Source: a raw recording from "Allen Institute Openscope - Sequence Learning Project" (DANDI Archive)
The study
Head-fixed mice on a running wheel passively watch three 2 s greyscale natural movie clips (A, B, C) while a multi-plane two-photon microscope images four visual cortical areas at two depths each. Sessions in random order come before and after training in the fixed order A-B-C. The study asks whether neurons come to predict a learned sequence, and whether this is common to several areas.

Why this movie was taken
It is one excerpt of many, not chosen for what it shows, from a training session with no earlier one on record (repeats 399-409 of 500, 40 min in). Awake male mouse 703100, 135 days old, Cux2-CreERT2;Camk2a-tTA;Ai93(TITL-GCaMP6f); lateromedial visual cortex (LM), one plane 265 µm deep. GCaMP6f in upper-layer excitatory neurons brightens when a cell fires. Left: fluorescence, fixed contrast. Right: same field as dF/F against each pixel's median in this clip, 0% black to +36% white, extra smoothing; decreases are not shown. Flickering speckle is noise. 161 frames, 0 to 59.58 s, about 0.37 s apart, each averaging 4 raw frames; 1.2 µm pixels. Motion-corrected by the authors; bleaching not corrected. Clips run back to back: A starts at 0.8 s, B at 2.8 s, C at 4.8 s, repeating about every 6 s. The mouse runs throughout (3 s means 10-26 cm/s).

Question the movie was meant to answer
Which cells in this field change in fluorescence, when, and is there any relation to the clips, their order or running?

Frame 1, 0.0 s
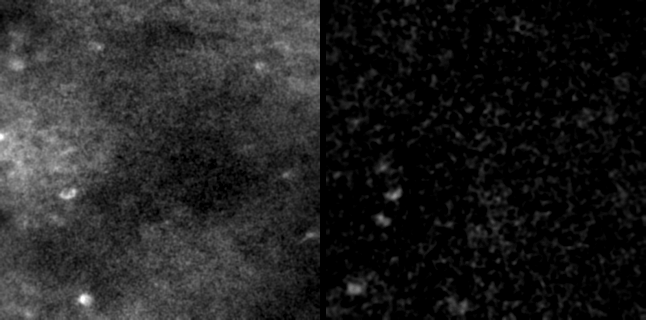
The field is a sheet of lateromedial visual cortex, a higher visual area driven largely by primary visual cortex and also by thalamic and feedback input. At this depth the GCaMP6f-expressing Cux2-lineage excitatory neurons probably lie in deep layer 2/3 or near layer 4. Spikes open voltage-gated calcium channels, and calcium binding brightens the indicator within about a hundred milliseconds. The signal then decays over several hundred milliseconds or longer, so brightness lags and smears firing. Between somata, dendrites and axons contribute a diffuse neuropil glow.

The experiment asks whether these cells follow particular clips, their learned order or the animal's running, which in mouse visual areas raises the activity of some neurons and lowers that of others [PMC8967903]. Ten repeats allow recurrence to be checked, but with a fixed order, clip preference and sequence prediction cannot be separated here.

At this moment clip C of the preceding cycle should be playing. Activity is sparse: one ring-shaped soma, its nucleus excluding the indicator, is above its own median, as are a close neighbour and a cell farther away, with a weaker patch nearby. The brightest compact soma shows no matching rise, so its high baseline probably reflects indicator load or sustained calcium rather than a fresh response. A single frame cannot say what drives the active cells.

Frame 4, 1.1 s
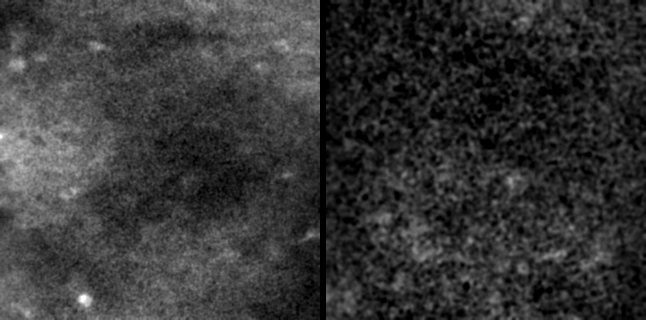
The population shifts from a few active somata to a weak, widespread rise in calcium, strongest in the middle and lower field. This is probably mostly neuropil: summed small signals from many dendrites and axons. It begins in the lower field by 0.4 s and is broadest at 1.1 s, so it starts before clip A (0.8 s) and cannot be only a response to A. Late clip C input or running-related arousal could contribute, and clip A may add to it by 1.1 s. The tissue stays in place sideways to within half a micrometre, so lateral movement is not the cause.

The ring-shaped neuron falls back within one sample, consistent with firing ending and GCaMP6f decaying. Its close neighbour stays weakly active, brightens sharply at 0.7 s, then fades, probably a second brief burst. Another cell or small patch, toward the opposite upper side, peaks at 0.4 s and is gone by 1.1 s. At 0.7 s, as clip C ends, a flash appears just below the brightest soma while that soma's own centre rises much less, so a separate neuron touching it has probably fired briefly.

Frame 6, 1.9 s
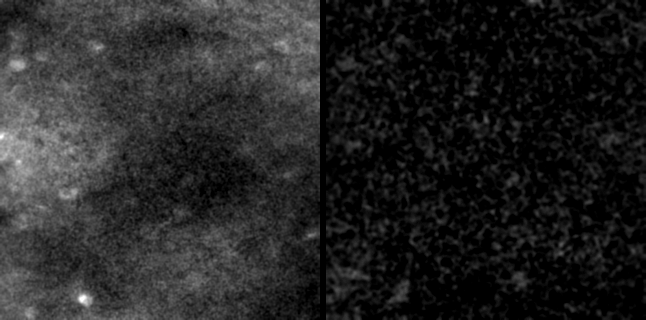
The shared calcium rise subsides while clip A is still playing, so A's onset is not followed by sustained population activity here. The diffuse signal weakens by 1.5 s, and by 1.9 s most of the tissue is near or below its own median. That is fast enough for GCaMP6f to decay once summed neuropil input drops. Resting cells keep their outlines as the haze falls, so nothing here calls for a change of focus. The mouse keeps running throughout, so running alone does not hold the signal up, though second-to-second changes in speed or arousal could still matter.

Against this decline, a cell or thick process beside the brightest soma fires, probably in a short burst: a hazy patch flares at 1.5 s and only a weak remnant is left at 1.9 s. The brightest soma barely shifts and the glow extends beyond its edge, so movement is an unlikely cause. A small mid-field spot also fades gradually. Whether the burst belongs to clip A needs later repeats.

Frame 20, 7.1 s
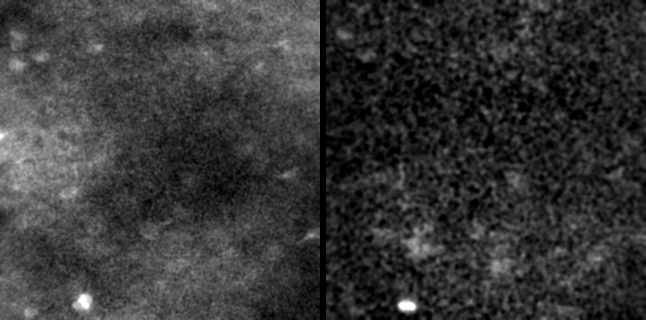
Different neurons fire as the cycle advances, and several in the left neuropil fire together as B gives way to C. A neuron in the upper left corner lights up late in clip A (2.6 s), peaks in B at 3.4 s and fades, then fires again late in C at 6.3 s, so it does not favour one clip here. A cell in the opposite upper corner jumps at 3.0 s, just after B starts. Late in B a soma inside the left neuropil is active at 4.1 s, and a compact soma above it at 4.5 s. By 4.8 s, right at C's onset, that compact soma is joined by strong signals in two neurons lower in the neuropil, with weaker firing near the right edge; all four fade during C. So tight a grouping suggests shared input, from late B content or the clip change.

At the end of C, the neuron touching the brightest soma fires again: it is rising by 6.3 s and bright at 6.7 and 7.1 s while other somata hold position. A lower corner cell is active at 6.3 s. Diffuse calcium then rises again, reaching its height at 7.1 s, just after A restarts, with patches in the lower field. Both came at the same point about one cycle earlier, a first hint of clip-linked input.

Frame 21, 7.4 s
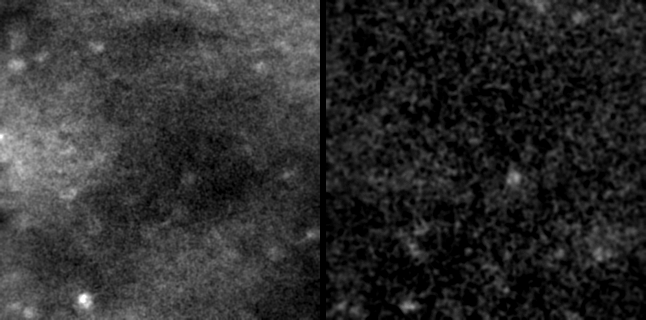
The shared calcium rise fades 0.6 s into clip A, about the same point in the cycle as the first decline, so the brief rise and fall around A's onset has now occurred twice. The patches in the lower field shrink to remnants within one sample, fast but possible for GCaMP6f decay after a drop in summed neuropil input.

Against this fall, a mid-field cell becomes more compact and brighter, having been only a weak haze at 7.1 s, so it is probably spiking as its surroundings quieten. A fainter cell in the lower right also stands out.

The neuron touching the brightest soma loses most of its signal between 7.1 and 7.4 s, leaving a rounder cell. This is what GCaMP6f clearing after a burst would give: the tissue does not shift sideways and the brightest soma stays put. Its firing therefore belongs to the end of C and the first moments of A, and it is a more specific candidate for clip-linked activity than the haze around it.

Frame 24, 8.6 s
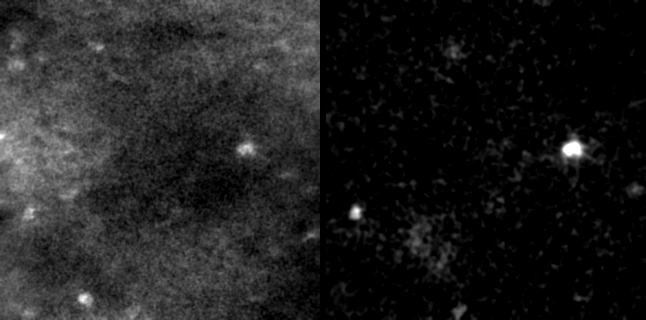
Late in clip A, firing concentrates in a few neurons while diffuse calcium stays low. The mid-field cell active at 7.4 s dims to a remnant by 7.8 s, as a patch just below it, probably a neighbouring soma, flares and then largely fades by 8.2 s. Next, a neuron toward the right of mid-field starts to rise at 8.2 s and becomes by far the strongest signal at 8.6 s. Its climb over two samples suggests spikes continuing in a burst, with calcium building faster than it clears. A smaller soma near the left edge also jumps at 8.6 s. Other somata keep their positions and the background is dark, so movement or a general focus shift cannot easily explain these two.

A hazy patch in the lower left, probably local neuropil or an out-of-focus cell, rises weakly alongside them. The upper left corner neuron, bright at this phase in the previous cycle (2.6 s), stays quiet, so its response to late A is not reliable.

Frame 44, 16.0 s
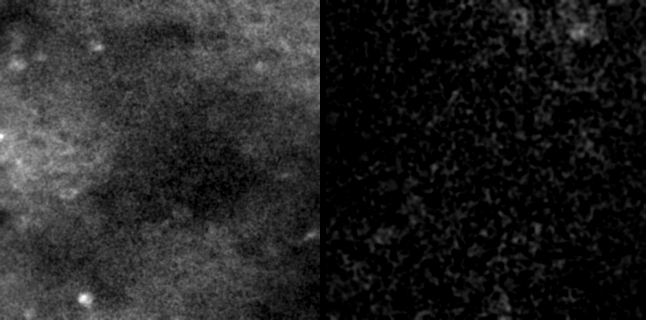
Firing passes to new cells as clips B and C play, and the next clip A recruits other neurons than the last. The neuron that burst at 8.6 s decays gradually to a remnant by 9.7 s, consistent with spiking having stopped and GCaMP6f clearing. During B a lower-field neuron fires strongly at 8.9 s, then an elongated profile at the right edge becomes intensely active by 9.3 s, with a tapering extension that suggests a cell body and proximal dendrite. Late in B, at 10.1 s, the left neuropil soma active at 4.1 s fires again at the same point in the clip. The compact soma above it returns at 10.8 s, as C begins, the moment at which it was bright one cycle before. A soma beside the neuropil follows at 11.2 s.

At the next C-to-A transition the neuron touching the brightest soma flares at 12.7 s, with only a weak diffuse rise. In A a lower-right patch is active at 13.0 to 13.4 s, a lower-field neuron bursts at 13.8 s, and a left-edge cell at 14.2 s. Neither neuron from 8.6 s joins them, so those two are not reliable from one A to the next. The recurrences near the B-to-C and C-to-A changes suggest that some cells do follow the clips. The field is nearly silent at 14.9 to 15.6 s, around B's onset.

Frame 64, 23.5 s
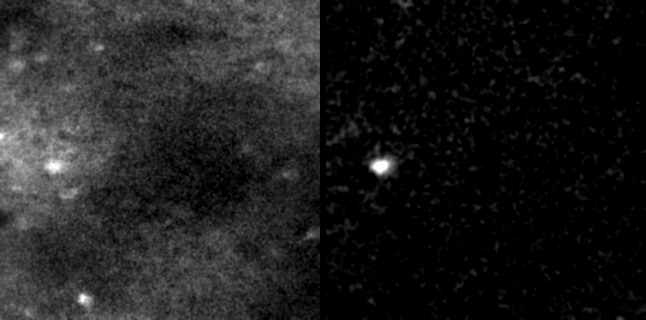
Two left neuropil neurons fire early in clip C, one of them repeating its response from the previous cycle. The stronger is weakly active from late B (22.0 to 22.7 s), then jumps at 23.1 s and stays bright at 23.5 s, probably a burst. Its ring-shaped neighbour stays in place and barely changes, arguing against movement. It was silent at the matching phase one cycle earlier, so it is not reliably tied to C. A second soma near the left edge of the neuropil is briefly active at 23.1 s; it also fired at 17.1 s, in both cases 0.3 s into C. The compact soma above the neuropil peaks at 16.8 s, the third B-to-C change at which it has fired, but it is silent at this one.

Late in C, at 18.6 s, the neuron touching the brightest soma fires again with lower-field haze, for the fourth C-to-A transition in a row. Such regularity points to cycle-linked firing. A lower right cell then rises in A (19.0 s), peaks at 19.4 s and fades by 20.9 s, as GCaMP6f decay would allow. The same cell was active in A at 7.4 and 13.4 s, so it is a good candidate for A-linked activity.

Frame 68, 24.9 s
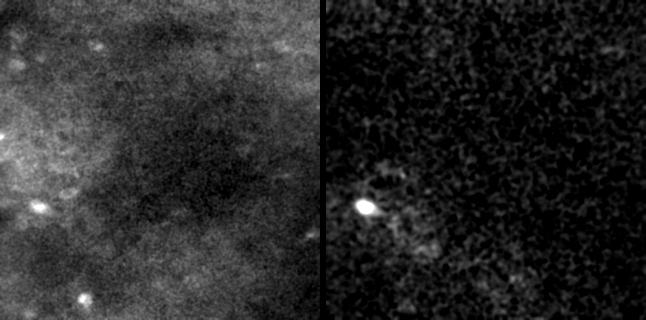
Firing passes from one neuron to another within the left-hand neuropil as clip C ends. The cell that burst at 23.5 s holds its calcium at 23.8 s, then fades to a faint remnant by 24.9 s, as expected when spiking stops and GCaMP6f clears. A second soma, just beyond the ring-shaped neighbour, appears at 24.2 s and climbs steeply through 24.9 s, probably from repeated spikes. Its rise precedes A's onset near 24.8 s, so A cannot have started it; late C input, anticipation of A or internal drive remain possible. The same soma also fired at 19.0 s, around the previous C-to-A change.

The upper left corner neuron also fires briefly, peaking at 24.6 s, close to its late-C phase at 6.3 s. Its earlier firing in A and B still argues against simple C selectivity.

Diffuse calcium begins rising at 24.6 s, with a weak flash from the neuron touching the brightest soma. That neuron has now been active at each of the five C-to-A transitions so far, which strengthens its link to cycle phase, although this response is small.

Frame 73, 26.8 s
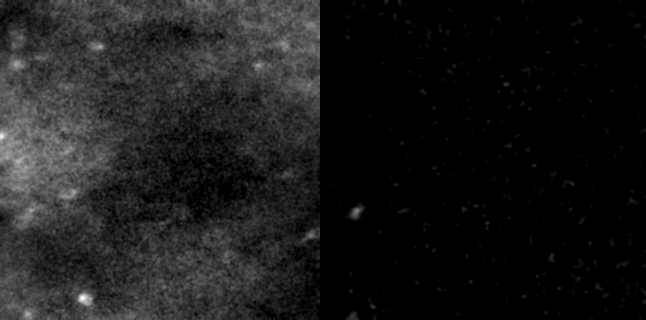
Two left-side neurons fire in late clip A at the phase they used before, as the burst from the end of C dies away. The bursting neuron's calcium is still high at 25.3 s, then decays steadily to a modest remnant by 26.1 s, as expected after repeated spikes end. A left-edge cell flares at 26.1 s, 1.3 s into A; it fired at that same delay at 14.2 s and, weakly, at 20.1 s. By 26.4 s activity is centred about a soma's width from the faded neuron, in the same small soma that jumped late in A at 8.6 s, again more than 1.5 s after A's onset. Both skip some cycles, yet neither has fired strongly at another phase, so they are candidates for responding to something late in clip A, or to time since its start. The second is dimming by 26.8 s, around B's onset.

Diffuse calcium again subsides during A, with a small flicker at 26.1 s, and reaches a deep low at 26.8 s, the usual A-to-B phase. Resting cells keep their outlines through these swings, so changing neuropil input is the simplest reading.

A weak lower right patch at 26.1 to 26.4 s lies away from the earlier A-linked cell, which stays quiet this time.

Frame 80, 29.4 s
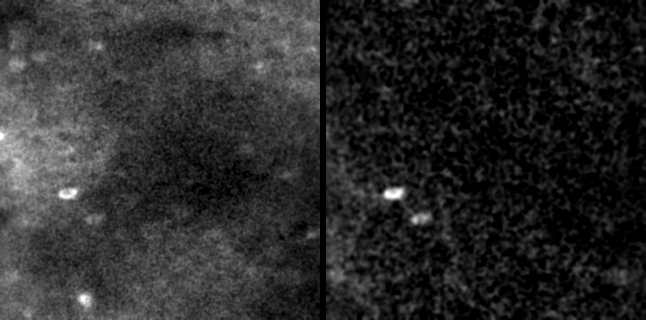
The ring-shaped neuron beside the left neuropil fires in two separate bursts, one in B and one in C. Its calcium jumps at 27.6 s, peaks at 27.9 s and is near baseline by 28.7 s, then rises more strongly at 29.4 s. The drop between peaks is GCaMP6f clearing after spiking stops, so the second rise needs new spikes. Firing under both clips argues against simple clip selectivity. A close neighbour rises with it at 29.4 s, hinting at shared input, but on the other side of it from the neighbour active in the first frame. A lower-field cell farther away fires late in B at 28.3 s and is fading at 28.7 s; it fired in B at 8.9 and 16.4 s too, at differing delays.

The neuron touching the brightest soma flares at 28.7 s and weakens by 29.0 s, amid renewed diffuse calcium around the B-to-C transition. Its firing is therefore not confined to the end of C: a weaker signal accompanied the same transition at 16.8 s. It may respond to something common to the ends of both clips, or to the change of clip, although it has not flared at the A-to-B changes.

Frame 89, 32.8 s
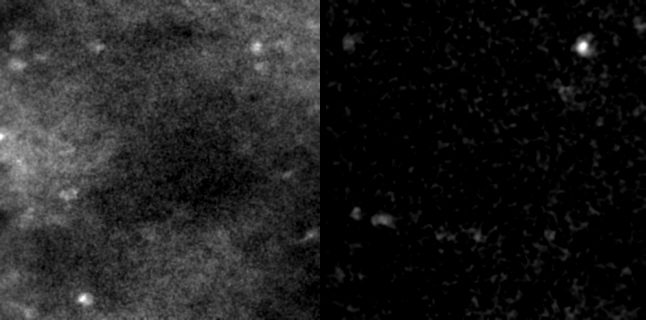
The ring-shaped neuron fires through clip C and again in A, while late-A neurons return on cue. Its calcium stays at a high plateau from 29.8 to 30.5 s, declines by 31.3 s, then clearly rises again at 31.7 s, 0.8 s into A, before fading. Its partner has gone by 30.5 s, so shared input did not sustain both equally. A lower left cell flares at 29.8 s and soon decays.

Around A's onset (30.9 to 31.3 s) the shared calcium rise returns strongly. The neuron touching the brightest soma fires at 30.5 to 30.9 s, and a neighbour below the ring-shaped cell joins at 30.9 s. The left-edge cell of 26.1 s follows at 32.0 s, beside a left neuropil soma: its third strong response about 1.3 s into A. The small soma of 8.6 and 26.4 s appears more weakly at 32.4 s, again late in A.

An upper right neuron fires abruptly at 32.4 s and is still bright at 32.8 s. It began before B's onset, so B did not trigger it. The background falls below its median at the A-to-B transition, as at 1.9 and 26.8 s, and this recurring low probably reflects reduced neuropil input late in A.

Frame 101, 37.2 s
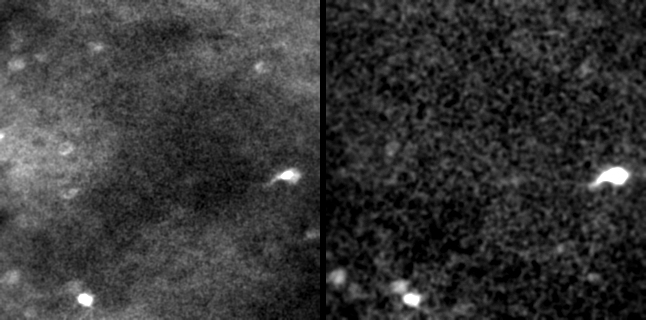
A neuron near the right edge fires what is probably an intense burst as clip A begins, filling its soma and a tapering process, probably the proximal dendrite, with calcium. It was moderately active in C (35.4 to 36.1 s) and back near baseline at 36.5 s, so the strong signal at 37.2 s needs new spikes and built up within about 0.7 s, straddling A's onset (36.9 s). The cell that burst at the right edge in B at 9.3 to 9.7 s lies some 75 µm away and is silent, so this is a different neuron. It was weakly active at C's onset at 4.8 s.

The brightest soma lights up as a whole cell in the same sample, its first clear burst of the movie; earlier flashes there came mainly from the neuron touching it. A hazy patch beside it brightens too, and the shared diffuse rise returns around A's onset, so a volley of common input is possible. The touching neuron is silent at this C-to-A transition, though it had fired at 34.6 s as B ended.

Before that, the upper right neuron fell silent by 33.5 s. A lower left soma fired in B from 33.9 s, stayed high into C and cleared by 36.5 s. A near neighbour of the upper right neuron was briefly active at 35.7 s.

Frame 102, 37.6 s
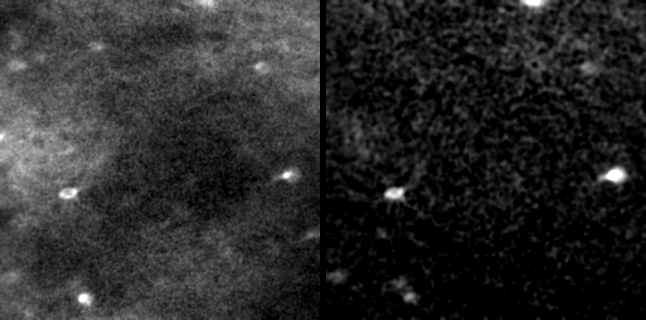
The ring-shaped neuron fires again 0.8 s into clip A, together with a cell at the upper border of the field, as the right-edge burst begins to decay. This is the neuron that burst in B, C and A between 27.6 and 31.7 s. It was near baseline at 37.2 s, then jumps within one sample. Calcium fills its cytoplasm around the darker nucleus, and faint extensions may be proximal dendrites. Another hollow soma just above it does not brighten, so firing is cell-specific. Its rise at 31.7 s had the same delay from A's onset, a hint of an A response in a cell that also fires at other times. The upper-border cell is cut by the edge of the field, which limits what can be said about it.

The right-edge neuron keeps a bright soma while its process dims and shortens, probably because the thin dendrite clears calcium faster or firing has slowed. The brightest soma loses much of its extra calcium after its burst at 37.2 s, and the lower left cells fade too.

Diffuse calcium falls early in A once more, after the brief rise around A's onset.

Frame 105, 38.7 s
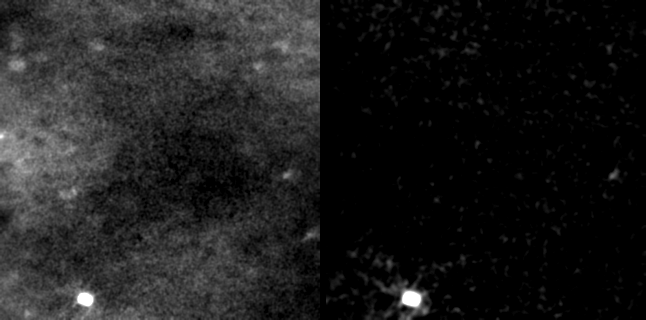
The brightest soma in the lower left bursts again, showing that its high resting fluorescence had not left the indicator saturated. After its brief whole-cell burst at 37.2 s it had decayed to near baseline by 38.0 s; it begins to rise at 38.4 s and the whole cell body is intensely bright at 38.7 s. The neuron touching it stays quiet, so the two fire independently. Faint streaks spread from the soma, probably calcium in proximal dendrites, perhaps with active neuropil around it. The rest of the field sinks below its median and other somata hold position, so movement cannot explain this jump. It comes late in A, just before B's onset near 38.9 s, so B cannot have triggered it. The cell did not do this in earlier late-A periods, so A alone does not reliably drive it.

The other bursts end. The ring-shaped soma and upper-edge cell fall sharply by 38.0 s, suggesting short firing, while the right-edge neuron fades gradually to a remnant, as GCaMP6f clears. The two late-A neurons on the left stay silent this time. The shared low near the A-to-B transition also recurs.

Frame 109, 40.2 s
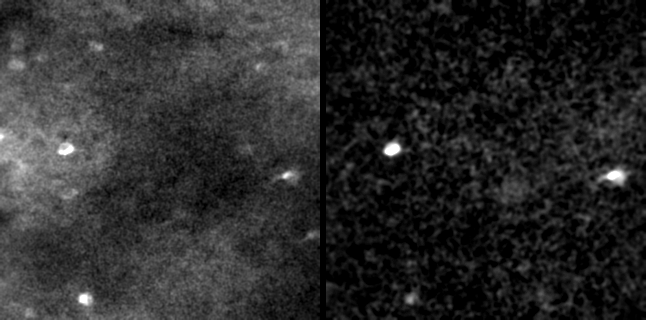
Two separated neurons start firing in the second half of clip B as the brightest soma's burst winds down. That lower-left soma is still bright at 39.1 s, then fades steadily to a weak remnant at 40.2 s, and the signal around it goes early. This fits GCaMP6f clearing over more than a second with few if any further spikes; B did not sustain the response.

The right-edge neuron falls from residual calcium to near baseline at 39.8 s, then jumps at 40.2 s with its tapering process visible, so it probably fires a new burst. Having fired in C (35.4 to 36.1 s), around A's onset (37.2 s) and now in B, it is recurrent but tied to no single clip. A soma in the left neuropil rises just as abruptly while the hollow cell below it does not. This is the soma active at 4.1, 10.1 and, weakly, 22.0 s, each time about 1.3 s into B, so it is a candidate for a late-B response that skips cycles; it also fired once in C, at 11.5 s. The upper-edge cell is modestly active from 39.1 to 39.8 s.

Diffuse calcium recovers from 39.8 s, again within B.

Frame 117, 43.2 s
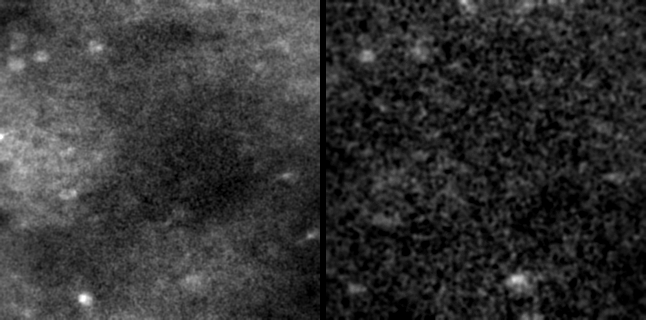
Late-B firing gives way to activity in other left neuropil cells, then to a quiet stretch within clip C. The left neuropil soma stays strongly active through 41.0 s, but by 41.3 s it is a faint ring and by 42.1 s it is gone, as expected when spiking stops and GCaMP6f clears. The right-edge neuron drops sooner, by 40.6 s, so its renewed burst was short. A cell lower in the neuropil is bright at 40.6 s, late in B. At 41.3 s the signal sits well to one side, in the soma that burst at the end of C at 24.9 s; it fires again at 42.5 s, just before A. It has now fired around three C-to-A transitions, but also early in C, so it is not strictly tied to that phase. At upper right a long, thin, kinked process lights up at 41.3 s and fades by 41.7 s, probably an active dendrite or axon, since nothing around it shifts.

Diffuse calcium is lowest at 42.1 s and recovers around A's onset (42.9 s), along with an upper left soma and a lower-field patch that also lit up at A's onset at 13.0 s. This recurrence supports cycle-linked input. The neuron touching the brightest soma is silent, as at the previous C-to-A transition, so it and the diffuse rise can come apart.

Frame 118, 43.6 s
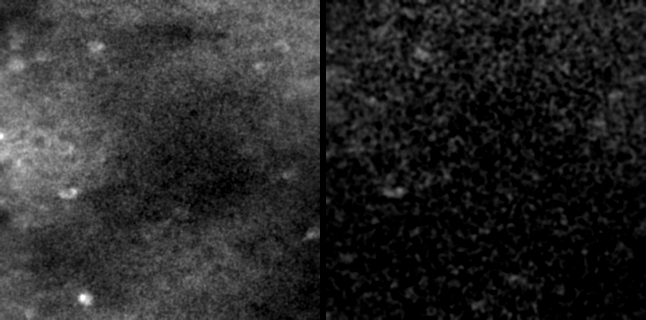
The shared calcium rise collapses 0.8 s into clip A, much as it did at 7.4 and 37.6 s, so the brief rise and fall around A's onset is one of the more repeatable features here. The lower field sinks furthest, while the upper field keeps some diffuse signal. The lower-field patch and the upper left soma almost vanish within one sample, which is fast for GCaMP6f to clear after spiking stops.

The ring-shaped soma at the lower border of the left neuropil brightens modestly. It is the neuron that fired at this same delay into A at 31.7 and 37.6 s, which makes a partial link to A more plausible, although it has also burst in B and C. The gain is weak and lies mainly along its lower rim, so at most a few spikes are likely.

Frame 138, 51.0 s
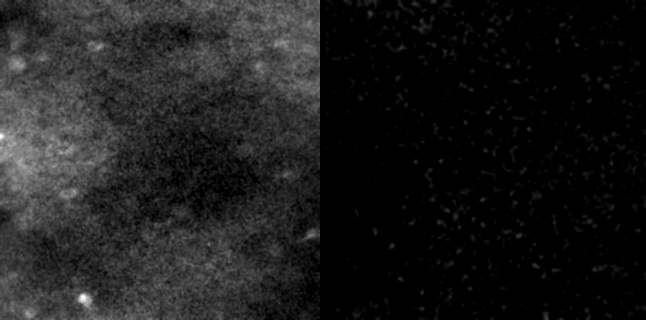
Clip B begins with only a few active neurons, C opens with a repeating response, and after late-C firing the field falls almost silent. At 44.7 s, around B's onset, a hazy upper right cell is active, with a weaker upper left one; both have lost most of their signal by 46.2 s. Right at C's onset (46.9 s), a soma low in the left neuropil fires strongly, with calcium extending into a thin process by 47.3 s, probably its proximal dendrite. It is the soma that fired just after C began at 17.1 and 23.1 s, and it has fired at no other phase, so it is a candidate for a C-onset or end-of-B response that skips cycles. A separate slanting process lights up at the left edge, probably a dendrite whose soma lies elsewhere. Both signals are gone by 48.4 s.

Late in C, the neuron touching the brightest soma fires from 48.4 s, peaks around 48.8 s and remains bright into A at 49.2 s: it has resumed its firing at the C-to-A change after skipping two. The lower right A-linked cell is weakly active at 49.2 to 49.5 s, and the small late-A soma of 8.6 and 26.4 s shows a modest signal at 50.6 s. By 51.0 s, just into B, the shared low returns.

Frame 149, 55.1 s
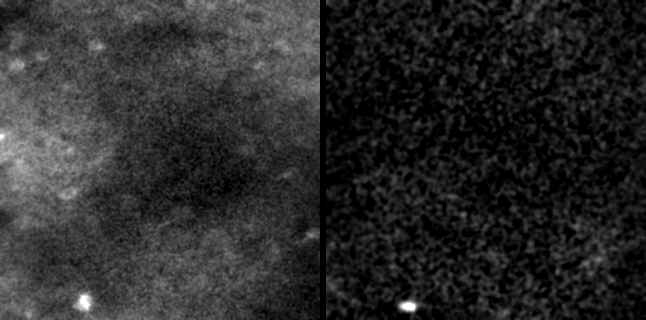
A few neurons fire in turn from late clip B through C, then the shared calcium rise returns as A restarts. A cell above the left neuropil is bright with thin extensions, probably dendrites, late in B (52.5 s) and gone by 52.9 s, so the burst was probably very short. Its weaker signals had mostly come in the second half of A (8.2, 13.8, 19.7, 38.4 and 50.3 s), so this response breaks its pattern. During C, a small upper-field cell, then the right-edge neuron of 37.2 s more weakly, are active. Late in C (54.4 s), a hazier neuron in the upper left fires while the background is low, and by 55.1 s it too has gone.

At 54.7 s, just before A's onset near 54.9 s, the neuron touching the brightest soma fires, and it stays bright at 55.1 s. It has now been active at eight of the ten C-to-A transitions, with other responses near the end of B. The brightest soma itself changes little and the tissue does not shift, so this is a neighbour's firing. Diffuse calcium rises with it between 54.7 and 55.1 s.

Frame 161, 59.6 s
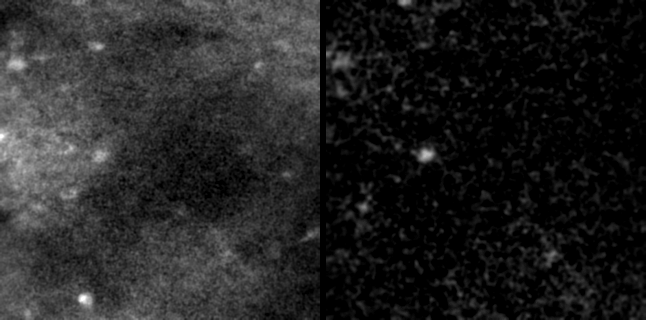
The sparse relay continues to the end: the shared calcium rise subsides during A, then new neurons fire through B into C. The neuron touching the brightest soma fades by 55.9 s, and by 56.6 s the A-to-B low has returned. In B, a small upper-field cell fires at 57.0 s. At 57.7 s several neurons along the lower border of the left neuropil, including the ring-shaped one, fire together, while the long, thin process at upper right that lit up at 41.3 s is active again, so it is probably one dendrite or axon.

At C's onset (58.8 s) the compact cell above the neuropil fires, then loses its signal by 59.6 s. It did the same at 4.8, 10.8 and 16.8 s, so it is a good candidate for the B-to-C transition, with skipped cycles between. A soma at the neuropil's edge, also active early in C at 11.2 s, peaks at 59.2 s and is still bright at 59.6 s.

Overall, the shared rise peaks within about 0.6 s of A's onset in all ten cycles, and its low falls near the A-to-B change each time. A handful of cells keep a preferred phase while missing some cycles; most fire irregularly. Running is known only as 3 s averages, too coarse to link to single bursts.

